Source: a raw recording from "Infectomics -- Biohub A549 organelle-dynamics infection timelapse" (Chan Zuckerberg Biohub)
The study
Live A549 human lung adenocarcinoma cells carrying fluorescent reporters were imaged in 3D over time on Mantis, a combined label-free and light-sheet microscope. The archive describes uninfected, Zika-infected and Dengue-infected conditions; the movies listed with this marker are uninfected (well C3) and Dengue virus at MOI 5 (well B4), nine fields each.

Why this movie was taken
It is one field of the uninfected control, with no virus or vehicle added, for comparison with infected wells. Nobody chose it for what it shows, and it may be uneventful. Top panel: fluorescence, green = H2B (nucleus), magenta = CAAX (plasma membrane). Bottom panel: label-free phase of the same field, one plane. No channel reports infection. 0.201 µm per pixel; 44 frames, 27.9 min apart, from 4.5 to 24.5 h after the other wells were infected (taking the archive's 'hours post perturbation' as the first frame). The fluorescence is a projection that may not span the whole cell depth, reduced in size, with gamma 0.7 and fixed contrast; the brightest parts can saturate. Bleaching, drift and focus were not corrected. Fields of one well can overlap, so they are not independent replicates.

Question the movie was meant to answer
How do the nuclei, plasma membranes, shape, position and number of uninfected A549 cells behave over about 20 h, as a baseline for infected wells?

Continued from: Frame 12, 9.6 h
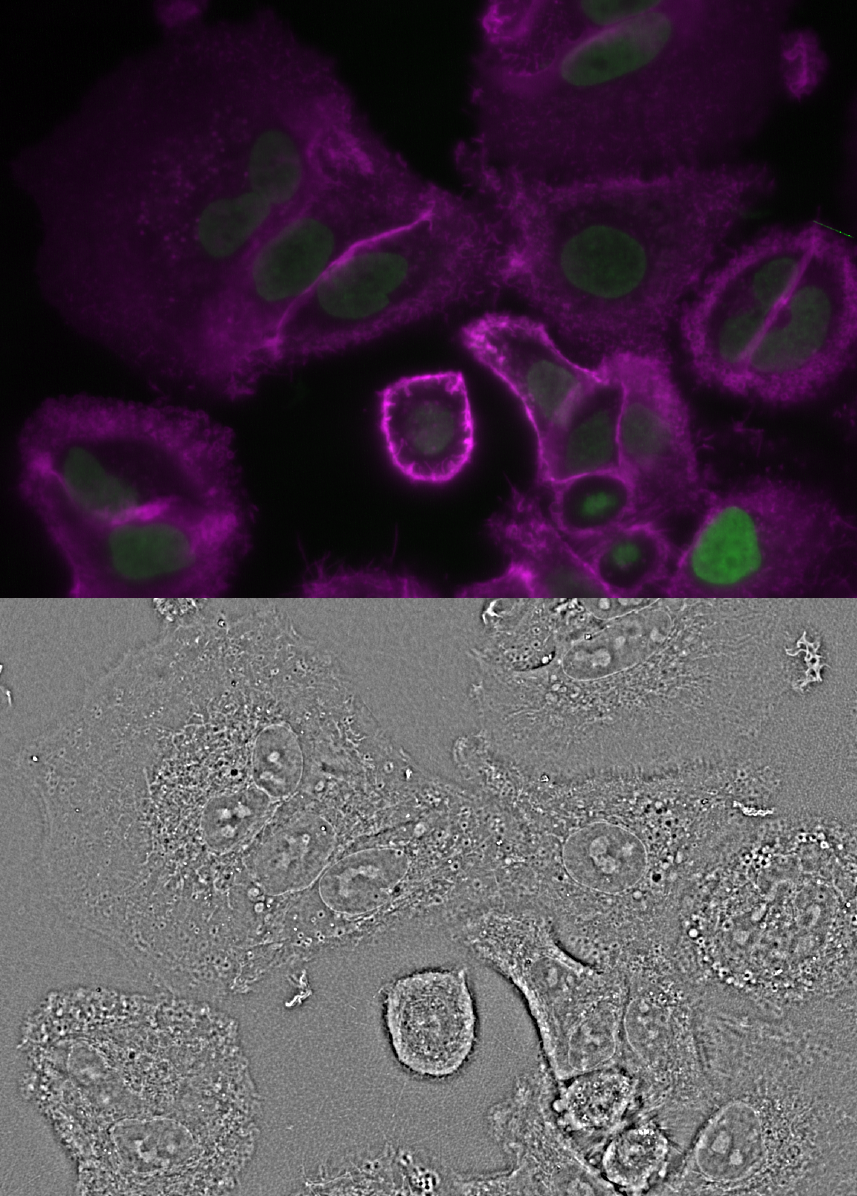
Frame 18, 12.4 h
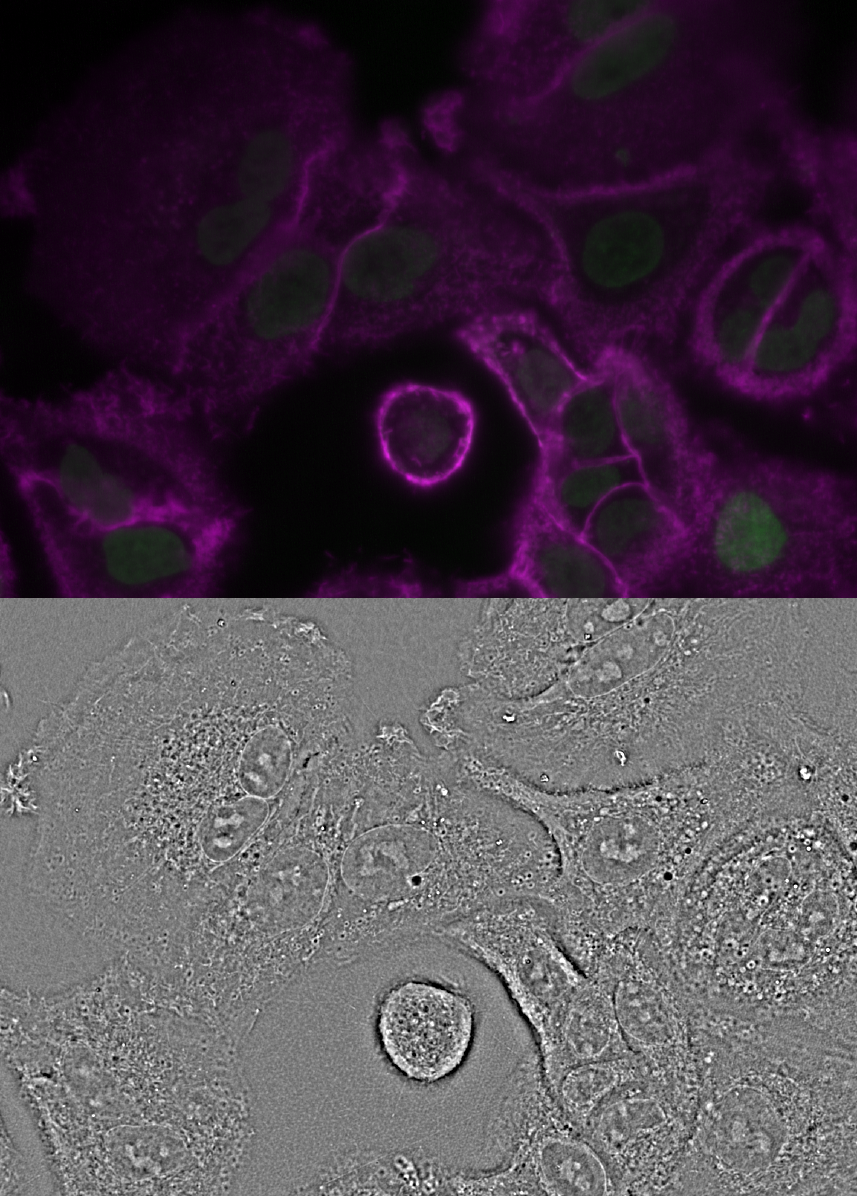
The second pair of daughters has rejoined the epithelial island, repeating the first pair's course: by 10.1 h both had flattened and their compact H2B had expanded into smooth, dim interphase nuclei. The gap beside the brightest nucleus closed as they spread. CAAX seams then sharpened around both daughter pairs, consistent with adhesive cortices pressing together, though CAAX cannot report cadherin or tight-junction assembly.

The large cells have also resolved their borders. By 11.5 h a CAAX seam separates the largest cell from the middle one, leaving it with two touching nuclei and no seam between them, so it is probably binucleate.

From 11.9 h the brightest nucleus becomes grainy and dimmer. Its nucleoli and outline persist in phase, the cell stays spread, and CAAX speckle appears over the nucleus at the same time, so a change in the depth sampled explains this better than prophase.

The crawling cell stays wedged, but its side facing the large cells has pulled into a concave, refractile arc as the adjoining cell spreads toward it. Contractile arcs between anchored corners could shape this edge. The lower-left pair has spread to meet the large cells. The compact cell has lost its pointed tip and rounded again, so any anchorage there did not support spreading; it shows no fragmentation or chromatin collapse.

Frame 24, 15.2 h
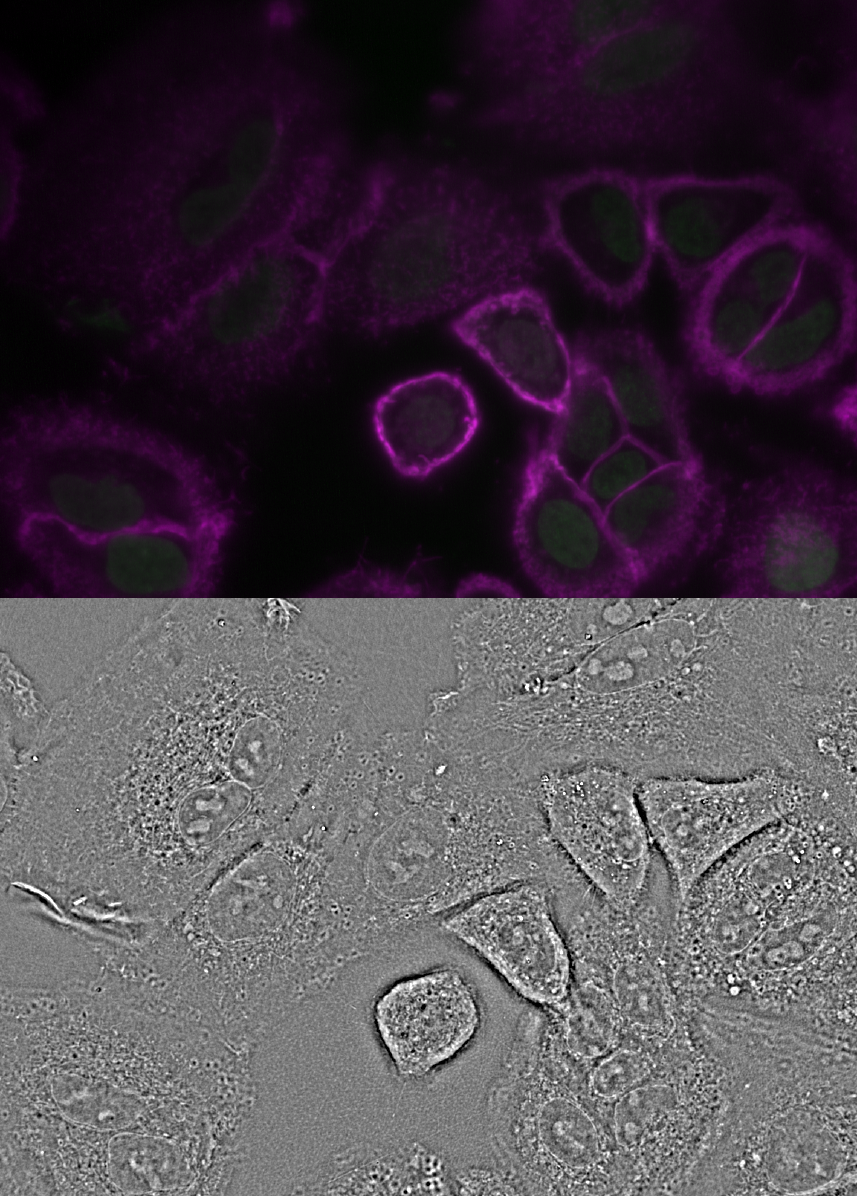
The crawling cell has divided, the third mitosis in this field, so its wedged position did not hold it. It withdrew its long arm by 13.3 h, then by 13.8 h rounded up with its chromosomes in a ragged plate, near metaphase. Retraction fibres still tethered it to its old footprint, while its broad borders with neighbours pulled away, so those were releasable contacts or overlaps. By 14.3 h two round daughters lay on either side of the former plate. Their H2B then expanded into smooth oval nuclei as they spread into cornered shapes, pressed together along a short seam; abscission remains unproven.

The elongated island cell pulled in its lower tail and by 13.8 h had thickened into a wedge, its refractile edge suggesting contraction or weaker adhesion, though its nucleus stays in interphase. CAAX seams now meet between the three large cells. The brightest nucleus remains grainy and uncondensed and has blurred in phase, which fits a change in depth or focus. The compact cell has gained corners but still does not spread.

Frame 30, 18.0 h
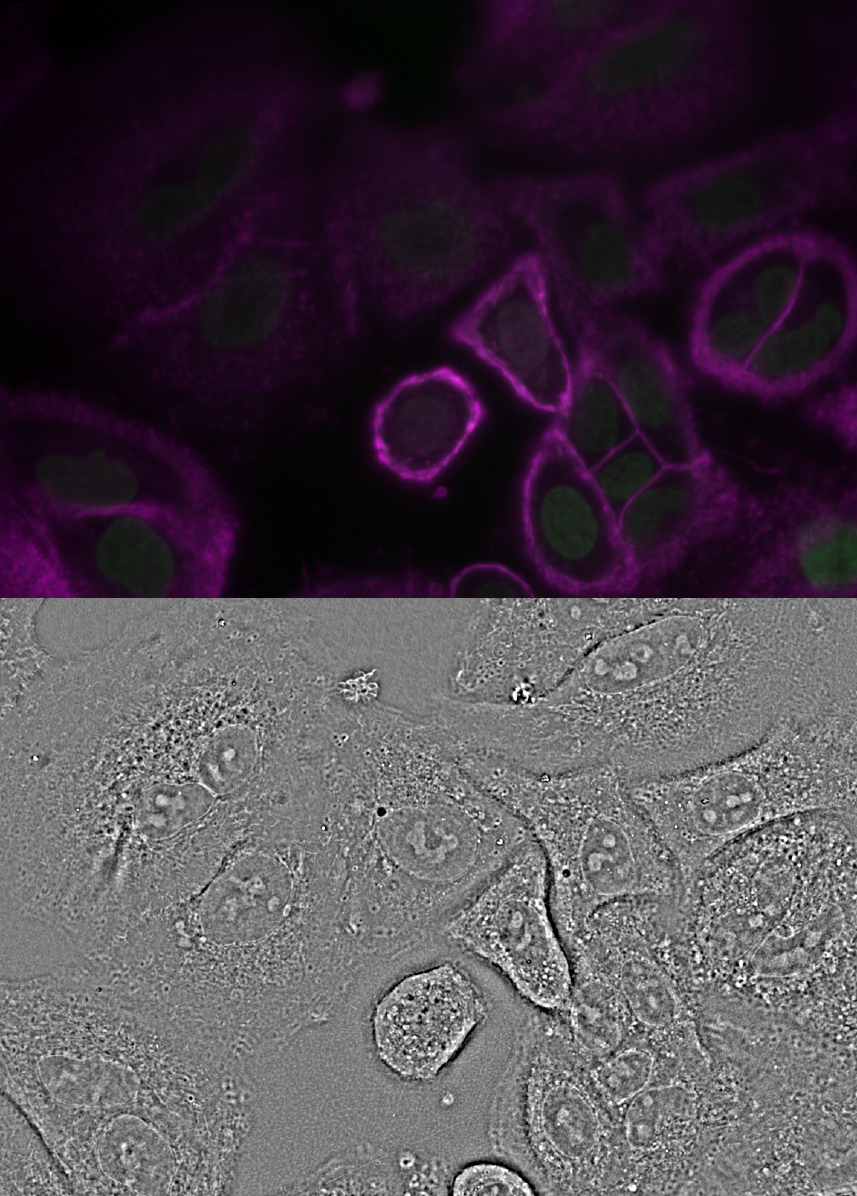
The third pair of daughters has flattened, taking longer than the first two pairs. From 15.7 h their bright CAAX rims dimmed and their nuclei widened, as expected when cells thin and adhesions rebuild. Unlike the earlier pairs, these sisters moved apart: their short seam was gone by about 16.6 h. One filled the space between the wedge-shaped cell and the upper neighbours while the other shifted outward. This makes abscission likely, although no midbody or cut is visible.

The large cells are coming apart. The cell with the notched nucleus has moved away from the middle one, their nuclei going from about 24 µm apart at 14.3 h to 39 µm at 18.0 h, and the seam once shared there has thinned to a thread. Its own migration or contraction could break the contact.

The wedge cell has extended a pointed corner upward alongside the incoming daughter but remains refractile and thick. In the island, seams between the older daughters have straightened, consistent with tension balancing across settled contacts, while the lower neighbour has drawn in its CAAX-dense corner and smoothed its outline. The brightest nucleus shows no condensed chromosomes, though a sharp straight boundary across its H2B, probably the edge of the sampled volume, limits that reading.

The compact cell remains rounded with an intact nucleus. A second rounded cell came partly into view at the field's edge at 16.6 h; its state is unclear. No visible cell divided or died.

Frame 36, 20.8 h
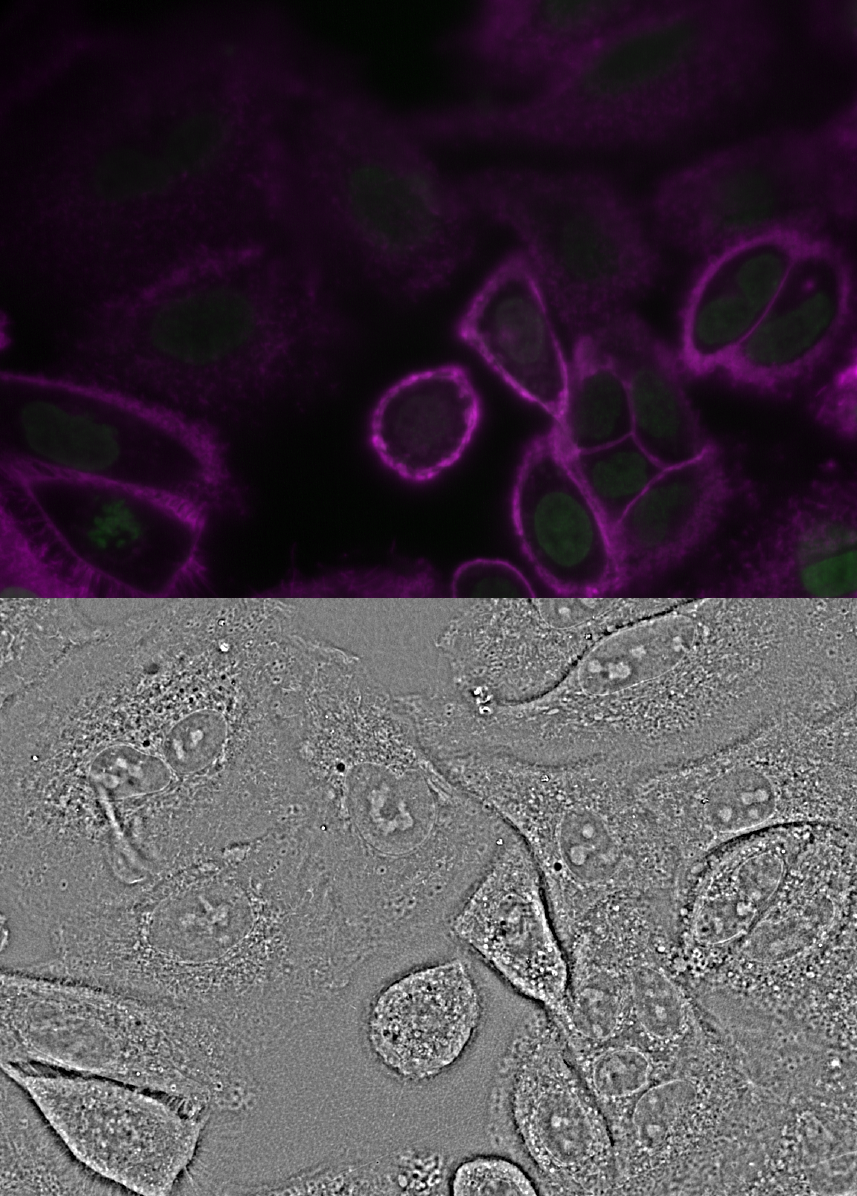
The lower cell of the lower-left pair has entered mitosis, the fourth in this field. Its H2B was still a smooth oval at 20.3 h, but its nucleoli were already breaking up in phase, as expected in prophase; it is now a small, ragged cluster of condensed chromosomes, and its nucleoli have gone. With no plate yet, this is probably prometaphase, after nuclear envelope breakdown. The cell is thickening and withdrawing but is still angular, so rounding is incomplete. Fine retraction fibres fringe its old footprint, and a gap has opened along its sister-like neighbour, whose H2B is still uncondensed within a complete nuclear outline.

The paired cells beside the island have drawn into a narrower, more refractile unit without losing their shared CAAX seam, perhaps through increased contractility. The largest cell keeps two touching nuclei with no clear CAAX seam between them, strengthening the binucleate reading, while its former neighbours continue to move off. The island's seams persist. The wedge cell remains thick, and so does the compact cell, although its footprint has widened from about 360 to 410 µm² since 15 h. No visible cell dies.

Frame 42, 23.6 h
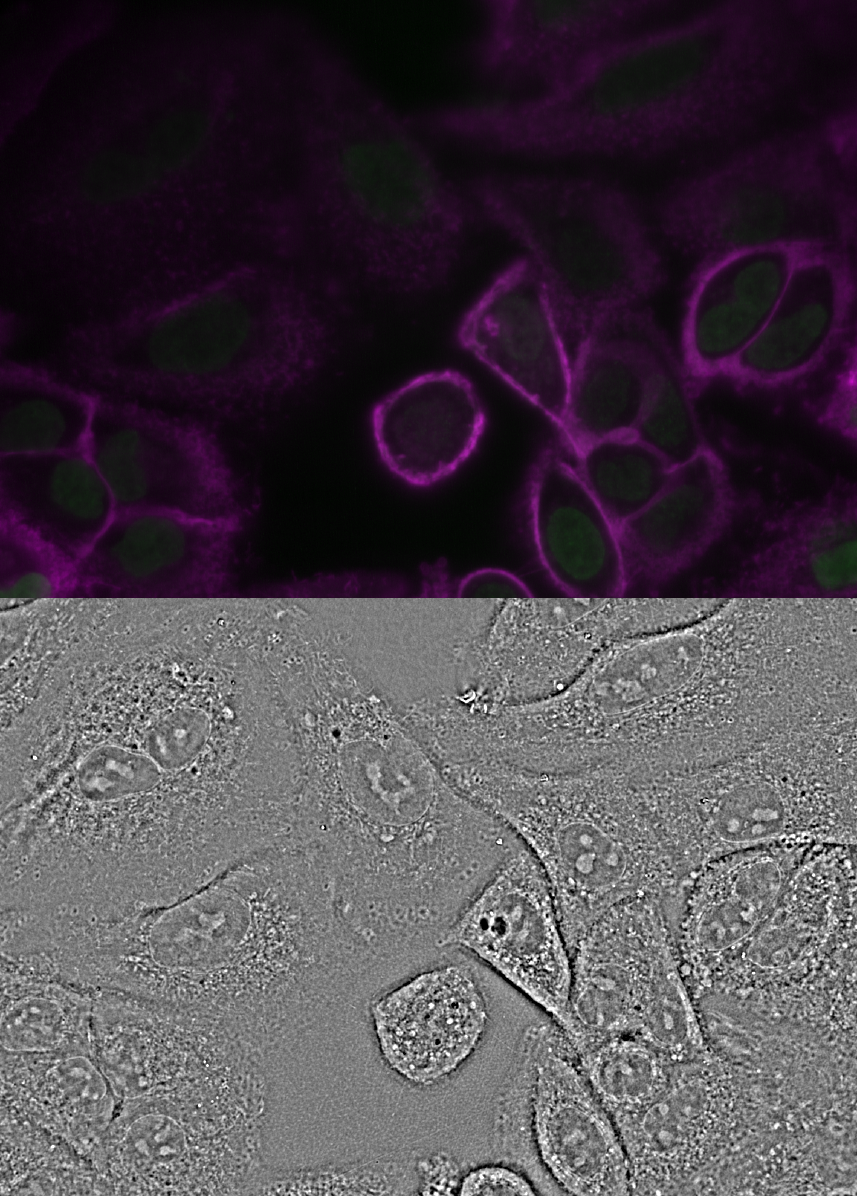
The lower-left pair has become a four-cell epithelial cluster through two nearly synchronous divisions, the field's fourth and fifth. By 21.2 h the lower cell had split into two small, round daughters tethered by CAAX-marked retraction fibres, while its upper neighbour held a ragged chromosome plate, probably late prometaphase or metaphase. That neighbour must have been in late G2 or prophase at 20.8 h. It divided by 21.7 h, as the first daughters' nuclei were enlarging. Such close timing would fit sisters sharing an inherited cycle length, though their birth was not seen. By 22.2 h all four had flattened, with smooth interphase nuclei, and their shared CAAX seams then persisted, so adhesion recovered quickly; abscission remains unproven.

The large cells no longer share their bright seams: the middle cell's nucleus now lies about 37 µm from the largest cell's nuclei and 49 µm from the notched one, roughly double the spacing at 12 h. In the island, a small gap has begun to open by 23.1 h where the two daughter pairs meet, so a settled contact can still loosen.

The wedge cell has acquired persistent dark inclusions in phase and brighter internal CAAX patches, perhaps enlarged endosomal vacuoles, though lipid droplets are possible for the inclusions. The compact cell remains thick, and no visible cell dies.

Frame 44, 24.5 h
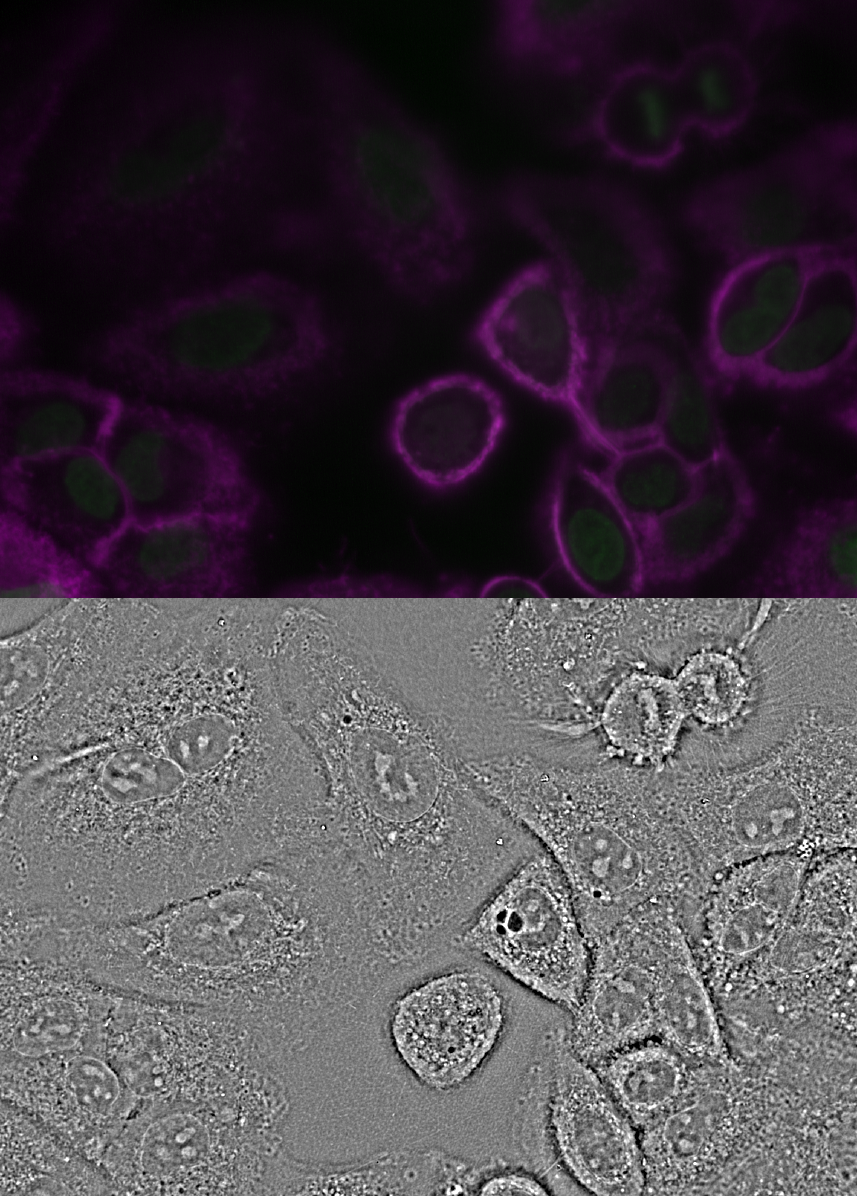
The upper neighbour, the elongated cell bordering the third division's daughters, is dividing, the field's sixth division and the first caught during furrowing. At 23.6 h it was spread, with smooth H2B and clear nucleoli. By 24.0 h its edges had withdrawn from the neighbours over fine retraction fibres, its nucleoli had gone and its H2B was irregular, consistent with prometaphase, though the body was still spindle-shaped. It now has two parallel H2B bars on either side of a deep CAAX-lined waist, as in late anaphase or early telophase: the spindle has separated the chromatids while an actomyosin ring probably draws the membrane inward. Fibres still anchor the outer ends, and cytokinesis is unfinished.

In the island, the gap between the two daughter pairs has lengthened into a slot roughly 10 µm long with CAAX along both sides, and the small daughter beneath it has become more refractile, as if contraction were pulling the contact open. The four-cell cluster keeps its seams and the wedge cell its inclusions; the compact cell and the rounded cell at the field's edge stay thick. Over 20 h this uninfected field shows shape switching, repeated mitosis, mostly rapid respreading and some loss of contacts, with no visible death. Rounding, poor spreading or an opening seam alone would therefore be weak evidence of infection.

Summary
A549 cells keep an adherent layer by balancing actin-driven spreading, contractility and neighbour contact, then briefly loosening these for mitosis. Here one cell repeatedly reversed direction from 5.0 to 7.3 h, wedged among neighbours by 8.7 h, and still withdrew to divide at 13.8–14.3 h. Other divisions occurred at 5.4–5.9, 9.2–9.6, 20.8–21.2 and 21.2–21.7 h; a sixth was furrowing at 24.5 h. The first already showed prophase signs at 5.0 h. Mitotic H2B condensed, chromatids separated, and the five completed pairs regained smooth interphase nuclei. Retraction fibres commonly tethered rounding cells to their old footprints; in other cells they guide daughters back over the mother's footprint (PMC7614879). Most daughters flattened within about an hour; the third pair took longer and its sisters moved apart, whereas the first two pairs stayed in the island behind sharpening CAAX seams. Contacts were also lost: the three large cells drew apart after about 15 h, and a gap opened between the island's daughter pairs from about 23 h. One compact cell stayed thick throughout, and an elongated island cell had thickened into a wedge by 13.8 h. No visible cell died.

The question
The movie answers this partly. Nuclei, outlines and divisions are clear: nuclei stay smooth or lobed in interphase (4.5 h), condense in mitosis (5.4, 20.8 h) and recover; cells reshape within one interval (5.0–7.3 h); some seams mature (12.4 h on) and others are lost (15–24.5 h). Five divisions finished and a sixth was under way, without visible death, so births drove local growth. Net number is uncertain because cells cross the field edge, and positions include whole-field shifts of about 3–5 µm early, between 8.7 and 10.1 h, and in the last hour. H2B falls to about a twentieth by 12.4 h and then levels, most like bleaching, so intensity is a poor baseline. One field cannot give a well-level rate, and it cannot show what infection changes.

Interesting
1. The compact cell and the later wedge cell are both thick, with strong CAAX rims; neither divides, and both come to hold dark inclusions, small in the compact cell from about 13 h and larger in the wedge from about 21 h. They could share a weakly adhesive or stressed state, but bright rims may merely reflect thickness, and the compact cell's footprint grew from about 360 to 425 µm² after 15 h, so it is not simply failing. A well-spread cell in another field of this well also develops large dark inclusions beside its nucleus, so inclusions need neither virus nor poor spreading. Paxillin, lysosome, lipid and viability dyes, with reporter level measured per cell, would test the link.

2. The largest cell keeps two touching nuclei, with no seam between them even after it parts from its neighbours, and does not divide over 20 h. This could be failed cytokinesis followed by arrest. p53 can hold tetraploid cells in G1 (PMC4224386) and A549 has wild-type p53 (PMC6835885), but whether failed division alone triggers arrest is disputed (PMC554097), and a long cycle would look the same. Binucleation is likely, arrest a guess. Three-dimensional membrane imaging, DNA content, p21 staining and longer tracking would help.

3. The lower-left neighbours divided about 28 minutes apart. Sister cells often have similar cycle lengths (PMC7018508), so these may be sisters, but one pair could coincide by chance. Confidence is low. Lineage tracking with a FUCCI reporter, compared with unrelated neighbours, would distinguish these.

